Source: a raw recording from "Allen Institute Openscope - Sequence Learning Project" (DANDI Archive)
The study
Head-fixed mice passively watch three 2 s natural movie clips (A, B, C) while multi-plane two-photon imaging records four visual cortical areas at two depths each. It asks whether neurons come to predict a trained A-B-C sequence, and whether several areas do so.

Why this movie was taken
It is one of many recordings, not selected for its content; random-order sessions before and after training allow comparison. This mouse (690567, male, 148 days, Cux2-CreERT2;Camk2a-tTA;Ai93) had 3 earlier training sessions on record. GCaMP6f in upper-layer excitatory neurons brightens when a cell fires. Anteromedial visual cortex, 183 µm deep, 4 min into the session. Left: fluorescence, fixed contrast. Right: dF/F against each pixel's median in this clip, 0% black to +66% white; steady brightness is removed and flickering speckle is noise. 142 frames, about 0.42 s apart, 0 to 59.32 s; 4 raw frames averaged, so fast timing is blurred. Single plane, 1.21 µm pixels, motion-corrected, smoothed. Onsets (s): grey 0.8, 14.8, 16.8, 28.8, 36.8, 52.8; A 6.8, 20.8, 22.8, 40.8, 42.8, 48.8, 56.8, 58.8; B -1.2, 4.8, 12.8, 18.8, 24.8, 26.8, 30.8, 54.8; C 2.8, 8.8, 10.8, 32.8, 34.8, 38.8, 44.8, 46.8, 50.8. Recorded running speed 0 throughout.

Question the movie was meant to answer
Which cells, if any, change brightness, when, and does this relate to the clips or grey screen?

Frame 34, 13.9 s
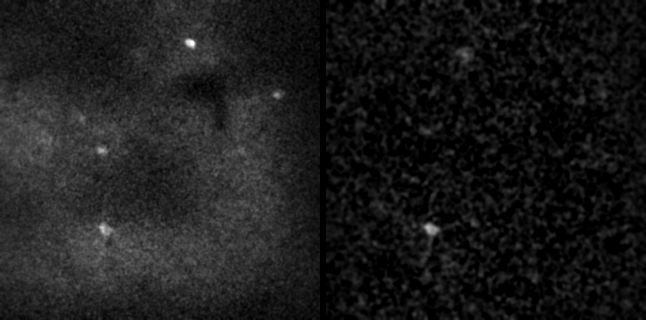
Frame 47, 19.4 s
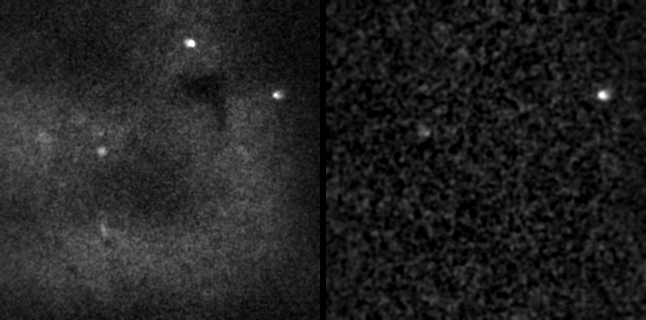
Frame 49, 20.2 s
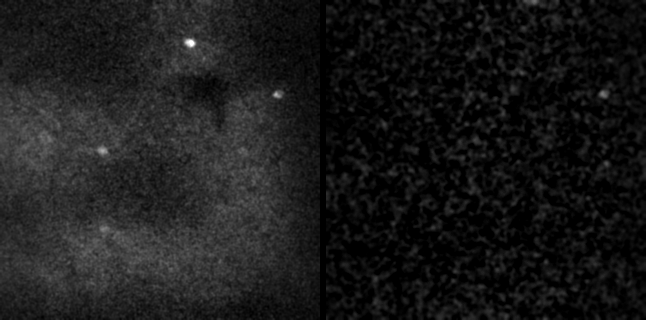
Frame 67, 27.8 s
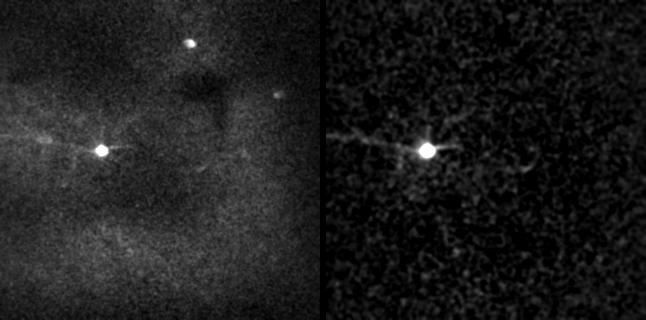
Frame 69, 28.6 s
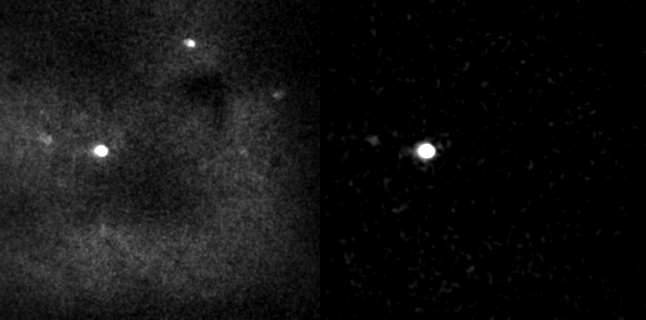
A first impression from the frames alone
A neuron that appears to respond to A only when A follows B. Seen: this cell brightens about 0.2-0.4 s after A onset at 7.2, 21.0 and 57.2 s. These are the only three B-to-A transitions. It gives no clear response to the five A clips preceded by A or C (22.8, 40.8, 42.8, 48.8, 58.8 s), or when B is followed by grey, B or C. If the 3 of 3 versus 0 of 5 split were chance, random assignment would give it once in 56, but many cells were inspected afterwards. Inference: the cell needs both the preceding and the current clip, so it could signal a transition, a violation of the trained order (B should lead to C), or a B afterimage summed with A onset. Alternatives are adaptation of an ordinary A-onset response after A or C, or a weak response missed under noise. The background does not predict a pair-selective cell in the untrained direction.

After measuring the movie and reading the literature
A clip-A start cell, not a B-to-A detector
A nerve cell that seemed to fire only when film clip A followed clip B also fired at the start of A in one of five other A clips of the same recording, and four days earlier what appears to be the same cell fired at the start of five of eight A clips, none of which followed B.

The test that would decide this directly, all four predecessors of clip A within one session, cannot be run: this minute has no A after grey and the matching minute has no A after B. What follows is therefore partly a comparison across days.

The first reader saw a faint neuron brighten at the start of clip A each time B came before it and proposed that it needs the pair. The neuron and the three events (3 of 3) are real. They come from one soma, with neuropil-corrected increases of 15-30%, negligible movement and no response when B leads elsewhere (0 of 5).

The exclusivity does not hold. One of the five other A onsets, A after A at 42.8 s, also evokes a response; summed over three time bins it equals two of the three B-to-A events. Coarse time bins helped to hide it. With four of eight A onsets responding, the chance that all three B-to-A onsets are among them is 0.07, and inspecting 45 cells gives at least one perfect pair separation in 44% of relabelings. By peak size, however, B-to-A remains the most extreme of 56 labelings.

Four days earlier in the same field, an active soma lies 1 pixel from the predicted place; a chance match within 3 pixels has probability 0.018, and local structure correlates at 0.96. Only 11 of 45 candidates find such a partner, so identity is likely, not certain. That soma responds to five of eight A onsets, none preceded by B: four of four after grey (one weak, z 3.6), one of three after C, none of one after A. It responds to nothing else. The neuron is best described as tuned to the opening of clip A.

A history effect may remain: after grey or B, 7 of 7; after A or C, 2 of 9 (P 0.003, or 0.02 at a stricter threshold). The grouping was chosen afterwards, and running differs between days. A larger visual jump or less adaptation after grey and B could cause it, but this is untested. Recency of A alone does not explain it, since A failed after a 16 s absence yet responded straight after another A.

The nearest paper opened reports sparse, precisely timed movie episodes with variable gain in mouse V1; dependence on the previous image is known in ferret visual cortex. Left as new is at most one AM cell with a possible predecessor effect. A learned violation signal is neither shown nor excluded: one paper found no elevated activity to substitutions, another found gain increases to unexpected gratings. The record describes no such cell. The only other movie with repeated B-to-A onsets, in PM, has no such cell among 94.

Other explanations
Modifier of the A response (within the A-onset explanation):
1. Visual step at the cut, or adaptation by shared content: about 55%. For: B/grey 7 of 7 against A/C 2 of 9. Against: A failed at 40.8 s although A was last shown 16 s earlier, and responded at 42.8 s straight after A, so recency of A alone fails. Needs the stimulus frames, which are unavailable.
2. Plain trial-to-trial unreliability: about 25%. For: chance 0.07 in this clip, 44% multi-cell null. Against: the pooled split.
3. Running: about 10%. For: on day 144 two failures at 42-46 cm/s and the weakest hit at 54. Against: one failure at 24 and hits up to about 30 there; running was 0 throughout the main clip.
Outside it:
4. Suppression of a learned C-to-A order: about 4%. C-to-A responds in 1 of 5; untrained A-to-A is also only 1 of 4; whether the trained loop had gaps is not in the record.
5. Pair or violation cell for B-to-A, acquired between days: about 5%. Not excluded, because the full within-session test could not be run.
6. Artefact, movement, neuropil or different somata in the main clip: under 1%.

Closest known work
Nearest: PMC8397750 (opened): mouse V1 neurons answer repeated natural-movie clips with sparse, precisely timed episodes whose gain varies across trials and weeks. Same: brief firing at a fixed time in a clip, variable in size. Differs: V1, one movie, predecessor not varied. Left as new: at most one AM cell whose clip-onset response may depend on the previous clip.
PMC2860500 (opened): ferret areas 17/18; the first 90 ms after a pattern change reflects the difference between current and previous pattern. Same: dependence on the previous image. Differs: anaesthetised, static patterns, multiunit.
PMC10849505 (opened): sequence learning in mouse V1 layer 2/3; omission responses grow, substituted familiar stimuli give no elevated activity. Differs: gratings, V1.
PMC9981605 (opened): unexpected gratings raise gain in V1. Goes somewhat against dismissing a violation signal. Differs: gratings, expectation built within the session.
PMC8967903 (opened): running correlates on average with lower activity in AM during stimuli.
PMC10724159 (search abstract only): V1 adaptation scales with stimulus probability.

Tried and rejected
Different somata: rejected. Motion and whole-field brightness: rejected. Neuropil: ring z 0.2-1.4 at the four event peaks, subtracted. Random event times: rejected. B-offset response: 0 of 5 main, 0 of 7 earlier (maximum z 2.6). Recency of A alone: not sufficient. Other B-to-A cell in this clip, (52,100): its activity starts late in B, and on the earlier day its match fires at the end of B whatever follows. Single B-to-A hits in two movies: uninterpretable.
Raw-data handling: averaging four frames (0.42 s bins) could split a brief response between bins. Three-bin sums leave the four failures at z 1.1 or less and raise the A-to-A event to the level of two B-to-A events, so averaging helped to create the apparent exclusivity but not the events. The dF/F baseline and display cannot create them, since they are seen in the left-panel intensities too. A single plane and smoothing could mix overlapping cells. The 59 s excerpt, with 8 A onsets and no grey-to-A, is the main reason the cell looked B-dependent; the full session was not available.

